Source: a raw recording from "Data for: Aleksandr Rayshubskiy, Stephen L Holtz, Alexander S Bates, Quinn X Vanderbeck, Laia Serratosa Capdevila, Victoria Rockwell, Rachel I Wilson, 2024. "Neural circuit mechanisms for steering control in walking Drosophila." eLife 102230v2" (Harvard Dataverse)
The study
The authors study steering control in walking Drosophila. This part of the deposit holds 177 volumetric two-photon trials of the central complex, from four experimental and four control flies. File labels suggest GCaMP6f in E-PG compass neurons and pump puffs (presumably ATP) meant to activate P-EN1 neurons through P2X2; controls lack the P-EN1 driver. All this is inferred.

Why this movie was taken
It is one trial of the collection, not chosen for its content: experimental fly 22, trial 3, living, inferred to be tethered on a ball. Top: green is channel 1 (inferred GCaMP6f), magenta the red detector (source unknown). Bottom: green dF/F of the same field, black-red-yellow-white for 0 to 1.6; F is each pixel's 20th percentile. 250 frames, 0.2421 s each, 0 to 60.5 s. Inferred puffs at 6.0, 16.3, 34.3 and 53.3 s; dose and site unrecorded. Each frame averages 3 volumes of 16 planes, so depths overlap. Smoothed, no motion correction: brain movement can change dF/F. Neuropil unnamed (possibly ellipsoid body, seen obliquely); scale and orientation unknown. Walking is not shown.

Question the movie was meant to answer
Does the green calcium signal change over the trial, where in the field, and is any change related in time to the puffs?

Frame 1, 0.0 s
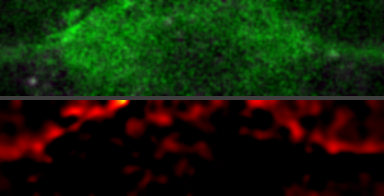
E-PG neurons, the fly's compass cells, probably fill this neuropil with GCaMP6f, so its brightness reports their calcium and, indirectly, their firing. In other work, E-PG arbors tile the ellipsoid body and their activity forms a single local bump that tracks heading. E-PG cells excite P-EN1 cells in the protocerebral bridge; P-EN1 cells also carry turning signals and project back to the ellipsoid body with an offset, so they can push the bump around as the fly turns. The experiment presumably puts P2X2, an ATP-gated cation channel, in P-EN1 cells, so an ATP puff should depolarise them and move the compass without a real turn. The first puff is expected at 6 s.

For now the network is before any stimulus. The labelled arbors glow diffusely as two broad lobes around a dimmer middle, one lobe somewhat stronger, but raw brightness mixes calcium with how much labelled membrane lies there. Relative to its own baseline, most of the neuropil interior is quiet, and no compact bump stands out. The modest increases follow the outer border of both lobes and the thin processes leaving them, a pattern that fits a slight brain displacement at least as well as E-PG firing.

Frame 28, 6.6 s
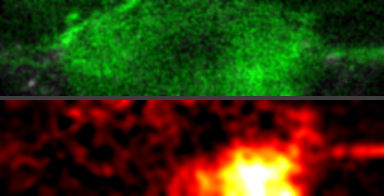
E-PG neurons in one sector of the neuropil are now strongly active, probably because the puff depolarised P-EN1 cells, which then excited their E-PG targets. At 5.3 s this sector, the lower part of the initially weaker lobe, was at or near its baseline. It begins to rise at 6.1 s, climbs steeply by 6.3 s and saturates the dF/F scale by 6.6 s, so the onset falls within about 0.3 s of the inferred puff. Raw GCaMP rises there too, while the labelled strands barely move, so calcium explains this better than brain displacement. The process leaving that lobe also brightens, but more weakly. The far lobe stays low, as expected if ring inhibition keeps activity to one bump.

Before the puff, a faint patch rose low in this lobe at about 2.2 s and gave way to one in the lower middle at about 2.9 s, which faded toward the other lobe by 5.3 s. That may be a weak, drifting bump. If so, activity has since relocated and grown much stronger. One response cannot exclude a spontaneous turn or a direct effect of the puff.

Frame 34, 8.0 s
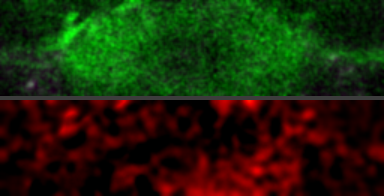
The strongly driven E-PG sector loses most of its activity within about a second, so the response is a brief transient, not a lasting new bump. Its dF/F stays saturated until 6.8 s, drops steeply through 7.0 and 7.3 s, and is about a quarter of its peak by 7.5 s. The signal halves in about 0.5 s, not far from how fast GCaMP6f itself can clear, so the extra firing probably stopped abruptly near 6.8 s, as ATP washed away, P2X2 closed or inhibition caught up.

Activity fades mostly in place: no comparably bright patch appears in a neighbouring sector or the far lobe, although the active patch meets the field's edge and could have partly left view. The outer margin and exiting process, brightest at about 6.8 s, dim with it, suggesting that they belong to the same active cells. The sector is not fully silenced: a faint, broad rise along the lower neuropil from the lobe toward the middle remains above the pre-puff level at 8.0 s, possibly a weak bump.

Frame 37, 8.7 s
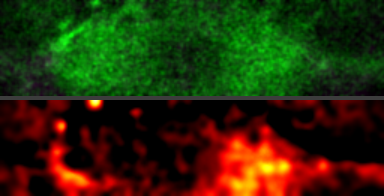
E-PG neurons in the lower part of the puff-responsive lobe grow active again without a new puff, about 2.3 s after the inferred one. Their dF/F builds in a compact patch from 8.3 s and widens at 8.5 s, while the raw GCaMP pattern stays nearly in place, so this onset is probably real calcium. It grows out of the faint lower activity left at 8.0 s, and the rise is slower and weaker than the puff response.

A bump may be re-forming there as the network recovers, or the fly may be turning or walking. Either way, this sector can activate without an immediate puff, which weakens the causal case for the first response.

At 8.7 s the whole labelled neuropil shifts, so the new crescent at the far lobe's margin, the isolated spots and part of the patch's final spread are probably displacement. The shift might reflect fly movement.

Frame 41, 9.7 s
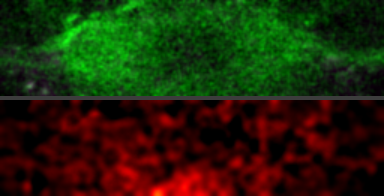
E-PG activity in the puff-responsive lobe peaks and then dies away, leaving a weaker patch in the lower middle, so the compass bump may have moved or its far flank may simply have lasted longer. The lobe is strongest at 9.0 s in both raw GCaMP and dF/F. Its dF/F then contracts downward at 9.2 s and forms two weak patches at 9.5 s, one in the lobe and one in the lower middle. By 9.7 s only the lower-middle patch stands out.

The brain returns toward its usual position between 9.0 and 9.2 s, when the far lobe's crescent and spots vanish, so part of that early drop, especially in the exiting process, is displacement. The later fading happens with little motion.

The lower middle, however, had already risen by 9.2 s and changes little while the lobe collapses, so fading of the lobe unmasks it at least as well as a moving bump explains it. The place matches the faint drift suspected before the puff, which slightly favours travel, and activity may also have left the field's edge. A real turn could explain the shift without any lingering ATP effect.

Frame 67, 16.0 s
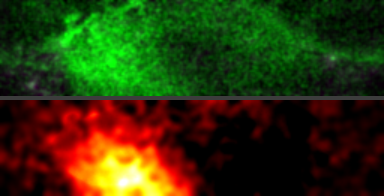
E-PG neurons in the lobe opposite the puff-responsive one, the lobe with the bright border strand, now carry a strong, compact bump, and it arises before the second inferred puff at 16.3 s. The bump is already broad at 15.1 s and near saturation at 16.0 s. Raw GCaMP rises with it while the border strand stays almost in place, so this is probably calcium. Between these times the bump's upper part weakens and its peak shifts down and toward the middle, as if heading changed. The other lobe sits at or below baseline, consistent with ring inhibition.

Earlier, the lower-middle patch faded by about 10.9 s, returned briefly at 11.2 to 11.6 s and was gone by 12.4 s. Weak activity then lingered in the puff-responsive lobe. At 14.8 s, during a brief brain shift, both lobes are moderately active with a dimmer gap between them, and one frame later only the far lobe is. The bump therefore more likely jumped, with one sector winning, than travelled along the lower neuropil, though poorly seen arbors could hide a path.

A turn, walking or arousal could explain this spontaneous bump. Strong activity without a recent puff further weakens attribution of the 6.6 s response to ATP.

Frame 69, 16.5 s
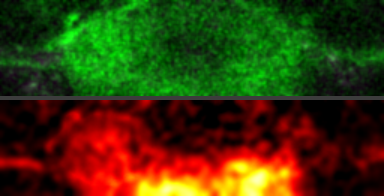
E-PG activity leaves the far lobe and appears in the lower middle and lower part of the puff-responsive lobe within one frame of the second inferred puff. At 16.3 s the spontaneous bump is still strong and slightly broader, while the puff-responsive lobe is at baseline. By 16.5 s that lobe's dF/F is near the top of the scale, and the old bump has fallen to a modest residue, about half its earlier level. P-EN1 cells probably drove these E-PG targets, and ring inhibition then silenced their competitors.

The same lobe responded at 6.6 s, so a second time-locked response strengthens the causal case that later spontaneous activity had weakened. A coincident turn or a direct effect of the puff remains possible.

The two bright patches joined by a weaker band could be a fast sweep blurred by averaging, or a jump. The brain stays in place across this step, and raw GCaMP falls in one lobe and rises in the other, so the exchange is calcium rather than displacement.

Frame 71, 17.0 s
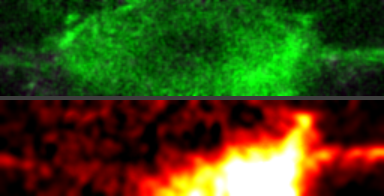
E-PG activity consolidates into one strong bump in the puff-responsive lobe, consistent with P-EN1 drive pulling the compass there and ring inhibition clearing the rest. By 16.8 s that lobe's dF/F is saturated, the lower-middle activity, still strong, has become a shoulder of the bump, and the far lobe's residue has dropped to about a quarter of the earlier bump. The lower middle and the puff-responsive lobe lit up together, and the lobe then outgrew its neighbour. A fast sweep ending in the lobe would look like this, but so would several sectors driven together with one winning.

By 17.0 s the active region reaches up the lobe's outer margin and into its exiting process, both also brighter in raw GCaMP. The same structures brightened about as long after the first puff, so this second response matches the first in place and timing and strengthens the link to the puff. The brain is still during these frames, so displacement does not explain it. Raw GCaMP in the lobe gains little between 16.8 and 17.0 s, so the core is close to its peak, and it is clearly brighter than after the first puff.

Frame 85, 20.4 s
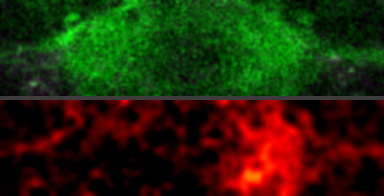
E-PG activity stays in the puff-responsive lobe for about four seconds after the second puff, and the far lobe does not regain its earlier bump. The network probably holds the new position through recurrent E-PG and P-EN1 excitation with ring inhibition, rather than snapping back, although continued turning could do the same. The first response, by contrast, collapsed within about a second.

The strong drive fades from 17.3 to 18.7 s: the saturated core shrinks to a compact patch low in the lobe, and the lower-middle shoulder disappears. At 19.2 s activity spreads up through the lobe, with raw GCaMP rising there, and by 19.9 s it is centred higher, as if the bump moved on around the ring. By 20.4 s the whole lobe is still moderately active, at about a third of its peak.

This second rise comes about 3 s after the puff, like the 9.0 s peak, which hints at a repeatable rebound. The outer margin and exiting process brighten again only modestly during it, well below their level at 17 s, so they may be shared with the lower sector more than with the upper one.

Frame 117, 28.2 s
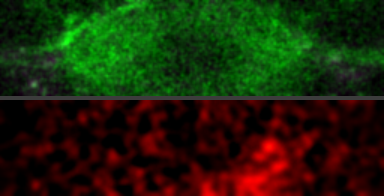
E-PG activity in the puff-responsive lobe switches off, then returns several times at lower strength with no puff, so this sector waxes and wanes on its own. By 21.6 s it is at baseline, and no other sector has visibly taken over. A moderate patch forms low in the lobe at 23.6 s, just after a brief brain shift, with raw GCaMP brightening there too. It lasts about a second and fades by 25.0 s, followed by a weaker flicker at 25.8 s. At 28.2 s a weak patch reaches from the lobe toward the lower middle.

The far lobe stays quiet in this stretch, so the compass probably keeps roughly the same heading while its gain varies. In other work, E-PG bumps weaken when flies stand still, so intermittent walking is a plausible cause, and the brain shift may mark a movement of the fly. Activity in poorly seen arbors remains possible. Such fluctuations also weaken the idea of a puff-locked rebound at about 3 s.

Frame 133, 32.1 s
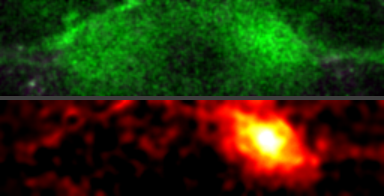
E-PG neurons in the puff-responsive lobe build their strongest activity since the second puff, and they do so about 2 s before the third is expected. The weak patch of 28.2 s is gone by 29.4 s and the network stays near baseline through 30.1 s. The lobe then becomes broadly active at 30.9 s, falls back sharply by 31.3 s, and saturates in a compact core at 32.1 s. Raw GCaMP brightens clearly in the same place, so small border shifts cannot explain it. The far lobe is mostly at baseline during both peaks, consistent with ring inhibition.

The final core sits higher than the 30.9 s activity, and the lower edge is now quiet, so the bump may have moved up the lobe as heading changed. Resumed walking or arousal could raise its gain, probably in bursts.

Saturation here is therefore not specific to puffs: timing and relocation, as at 16.5 s, are the better evidence. A third puff now would meet an already active sector.

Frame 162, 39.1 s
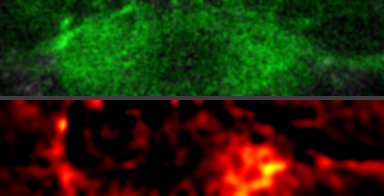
E-PG activity moves from the upper to the lower part of the puff-responsive lobe within about half a second of the third inferred puff, again ending where the first two responses appeared. The spontaneous bump is still strong and high in the lobe at 33.8 s and already fading at 34.0 and 34.3 s, so its decline began before ATP acted. The lower lobe is near baseline at 34.3 s and only weakly active at 34.5 s. It then jumps at 34.7 s and saturates at 35.0 s, with raw GCaMP brightening there and the brain still, while the upper core dissolves into it. The outer margin and exiting process brighten too, as after the earlier puffs. P-EN1 drive probably pulled the compass to this position. It came from the upper side this time, so the move runs the other way around the ring from the second puff's. A coincident turn remains possible.

The response is transient: it halves within about 0.5 s of its peak, like the first, and leaves moderate activity through the whole lobe that weakens from 36.2 to 38.6 s, while the far lobe stays near baseline. At 39.1 s the lower lobe rises again as the brain shifts. The crescents along the far margin are displacement, but the lobe brightens in raw GCaMP by more than the shift explains.

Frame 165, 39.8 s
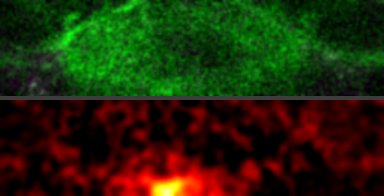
E-PG activity passes from the puff-responsive lobe to the lower middle in about half a second, as a compass bump would during a quick turn. At 39.4 s the far-margin crescents have largely faded while the lobe's lower core is at its strongest. At 39.6 s the lobe's peak is smaller and activity spreads into the lower middle. By 39.8 s that sector is near the top of the scale, with raw GCaMP brightening there, and the lobe is close to baseline.

The receiving sector grows as the lobe dims, so simple unmasking, possible at 9.7 s, does not explain this. Two brief peaks could still mean competition between sectors rather than travel.

The shift runs opposite to the second puff's displacement and comes over 5 s after the third, so P-EN1 cells probably carried a natural turn signal. Walking is not shown, and the bump is cut by the field's edge.

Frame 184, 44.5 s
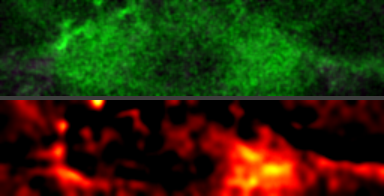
E-PG neurons in the lower middle hold the bump for about a second, then lose it gradually, and activity returns in the puff-responsive lobe without a puff. At 40.6 s the lower-middle bump is still strong and slightly broader, while the puff-responsive lobe is at or below baseline. This persistence favours a real relocation at 39.8 s over a momentary competing peak. The bump then fades nearly in place, leaving little by 43.7 s. That decline is slower than GCaMP6f clearance, so firing probably waned, perhaps as the fly stopped walking.

By 44.5 s the lobe is broadly active, with a clear raw GCaMP rise across it. The whole brain has shifted too, so the far-margin spots and crescent, and the exiting process's increase, are displacement; the lobe's broad rise is harder to explain that way. Renewed movement could explain both the shift and the stronger activity, as suspected at 8.7 s. Nothing bright crosses the lower neuropil beforehand: at 44.2 s both sectors carry only weak, diffuse activity, and the lobe lights within one frame. The bump therefore more likely re-formed there than travelled, unless it moved through poorly seen arbors.

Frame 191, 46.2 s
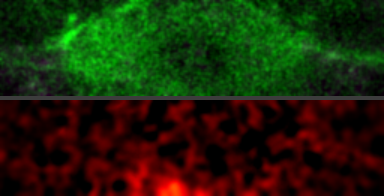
E-PG activity in the puff-responsive lobe fades over about a second, and activity then appears in the lower middle, about 12 s after the third inferred puff. At 44.7 s the far-margin spots have largely gone while the lobe is still strong in dF/F and raw GCaMP, confirming that most of its 44.5 s rise was calcium. Its activity weakens and contracts to a low core by 45.2 s, and only faint traces remain by 45.9 s. At 46.2 s a moderate patch stands out in the lower middle and the lobe is near baseline.

The direction matches the 39.8 s shift, so P-EN1 cells may again be carrying a natural turn signal. This handover is less clear, though: the old bump nearly vanishes before the new patch appears, with only weak, broad activity along the lower neuropil between them. The bump may have travelled at low gain, perhaps partly beyond the field's edge, or died and re-formed. The new patch is seen clearly in only one frame, so its persistence is untested.

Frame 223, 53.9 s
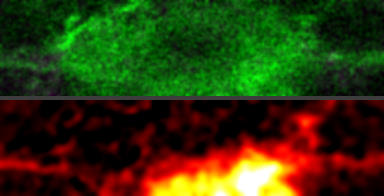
E-PG activity sweeps along the lower neuropil within about half a second of the fourth inferred puff, from the lower middle and adjoining part of the far lobe to the puff-responsive lobe, where all four responses have now ended. The 46.2 s patch holds until 46.7 s, so it was a real if weak bump, then spreads toward the far lobe by 47.4 s and vanishes by 48.8 s. A weak rise in the puff-responsive lobe at 51.3 s gives way to a strong spontaneous bump on the other side at 52.7 s, while that lobe sits at its floor, consistent with ring inhibition.

That bump is fading by 53.2 s but keeps its place at 53.5 s, with the puff-responsive lobe still silent. At 53.7 s the lower middle is brightest and activity already reaches the lobe. By 53.9 s the lobe saturates, raw GCaMP brightens strongly there, and its outer margin is active as after the earlier puffs. This graded order, lower middle then lobe, favours a fast sweep over a jump.

As at 16.5 s, a bump elsewhere was displaced toward this lobe, strengthening the case for P-EN1 drive. The brain hardly moves during the step, so displacement does not explain it. A turn that happened to begin then is not excluded.

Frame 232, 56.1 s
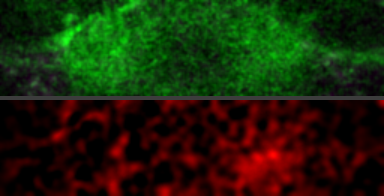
E-PG activity first consolidates in the puff-responsive lobe, then drains out of it and back along the lower neuropil, so the fourth response is brief like the first and third rather than held like the second. At 54.4 s the lobe is still saturated while the band into the lower middle has retreated, as after the second puff; a finishing sweep or winner-take-all competition would fit. The outer margin peaks with the lobe and dims with it, again suggesting shared active cells. The lobe then halves in about 0.5 s, the same rate as after the first puff and not far from GCaMP6f clearance, so drive probably ended abruptly.

As the lobe falls, the lower middle recovers: at 54.9 and 55.2 s a continuous band lines the lower neuropil, its weight shifting away from the lobe. By 55.4 s a compact bump occupies the lower middle while the lobe is nearly quiet, placing activity back toward its pre-puff side. The network may be partly returning to its earlier heading once P-EN1 drive ends, or the fly may be turning. It does not settle: that bump weakens at 55.6 s and is gone by 55.9 s, and weak, diffuse activity in the lobe contracts to a faint patch by 56.1 s.

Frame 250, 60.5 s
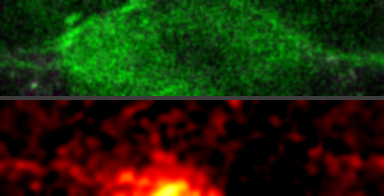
E-PG activity stays weak for about three seconds, builds briefly in the puff-responsive lobe, and then passes within half a second to the lower middle and adjoining far lobe, about where it sat before the fourth puff. The puff-responsive lobe's faint patch fades after 56.9 s, a weak patch appears beside the far lobe at 57.6 s, and little remains by 58.3 s. The puff-responsive lobe rises from 59.0 s to a moderate peak at 59.5 s, when the brain also shifts. By 59.8 s it has dropped and the lower middle has overtaken it; the bump there is strong from 60.0 s, with raw GCaMP brightening clearly by 60.5 s while the other lobe falls to its floor, consistent with ring inhibition.

This comes over 6 s after the puff, so a turn or resumed walking is likelier than direct P-EN1 drive. The order repeats the 39.8 s handover and favours a moving bump, although competition between sectors would look similar and the field's edge cuts it.

Across the trial, all four inferred puffs were followed within about half a second by a steep rise, from at or near baseline, in the same low part of one lobe, and three of them displaced a bump from elsewhere. No spontaneous rise in that part was as steep. That supports P-EN1 steering of the compass, but bumps also form and move without puffs, and walking is not shown.

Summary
E-PG compass neurons, inferred to carry GCaMP6f, normally hold one bump of activity around the ellipsoid body. In other work, P-EN1 cells shift that bump during turns, and inhibition suppresses competing bumps. Here the lower part of one lobe became strongly active from 6.3 s, just after the first inferred puff, and had lost most of that activity by 7.5 s. Weaker activity returned there and was followed by a weak lower-middle patch at 9.7 s. A spontaneous bump in the far lobe at 16.3 s gave way to the puff-responsive lobe between 16.5 and 17.0 s, just after the second puff, and activity persisted there past 20.4 s. That lobe then waxed and waned, forming a strong bump in its upper part at 32.1 s without a puff. After the third puff, activity jumped to the lobe's lower part at 34.7 s; it passed to the lower middle at 39.8 s and was back in the lobe at 44.5 s. After the fourth puff it swept from the lower middle into the lobe between 53.7 and 53.9 s, then drained back by 55.4 s. A last spontaneous handover left a strong bump in the lower middle at 60.5 s.

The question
Yes, largely. E-PG calcium changes repeatedly, mainly in the puff-responsive lobe, lower middle and far lobe, with raw GCaMP supporting the main changes. All four inferred puffs were followed within about half a second by a steep rise in the same low part of one lobe, from at or near baseline and with almost no brain movement. The mean dF/F there rose by about 1.4 to 1.6, against at most about 0.8 at any other time. Three puffs displaced a bump: from the far lobe (16.5 s), from the lobe's upper part, where it was already fading (34.7 s), and from the lower middle (53.7 s). In a control trial without the P-EN1 driver, ten puffs gave no consistent rise; the one that coincided with a strong bump came about a second after that bump began. In two trials of another experimental fly, nearly all of thirteen puffs were followed within about a second by activity in one lobe, usually leaving the other. This supports P-EN1 drive. Spontaneous bumps (16.0, 32.1, 60.5 s) are weaker relative to baseline than the puff responses, but they also appear and move quickly. One control trial, unknown dose and site, and the lack of walking data leave a puff-triggered turn possible.

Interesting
1. The four responses share an endpoint despite different starting positions. The bump came from the far lobe and lower middle at the second and fourth puffs, but from the opposite side of the endpoint at the third. The puff may recruit particular P-EN1 columns, setting the compass to a fixed place rather than rotating it by a fixed angle. Confidence is moderate with four puffs. Image P-EN1 cells in the protocerebral bridge while moving the puff site.

2. Responses persist differently: after the first, third and fourth puffs the signal halves in about 0.5 s, but after the second, also the largest response, it takes about 1.2 s and is followed by another rise, so activity lasts about four seconds. A larger ATP dose could explain both size and persistence, or recurrent excitation may hold the new heading only in some states. The difference is clear; its cause is not. Repeat calibrated puffs while tracking walking, in darkness and with a visual cue.

3. Bumps fade and return in one sector without a puff. Most of these rises accompany a brief brain shift in the same direction (8.7, 23.3, 30.6, 39.1, 44.5, 59.5 s), and they remain after in-plane registration. Fly movement may raise the bump's gain, although displacement in depth could mimic part of it. Confidence in the coincidence is high, in the explanation low. Correct motion in three dimensions, image the whole ring, and compare bump strength and phase with ball rotation.

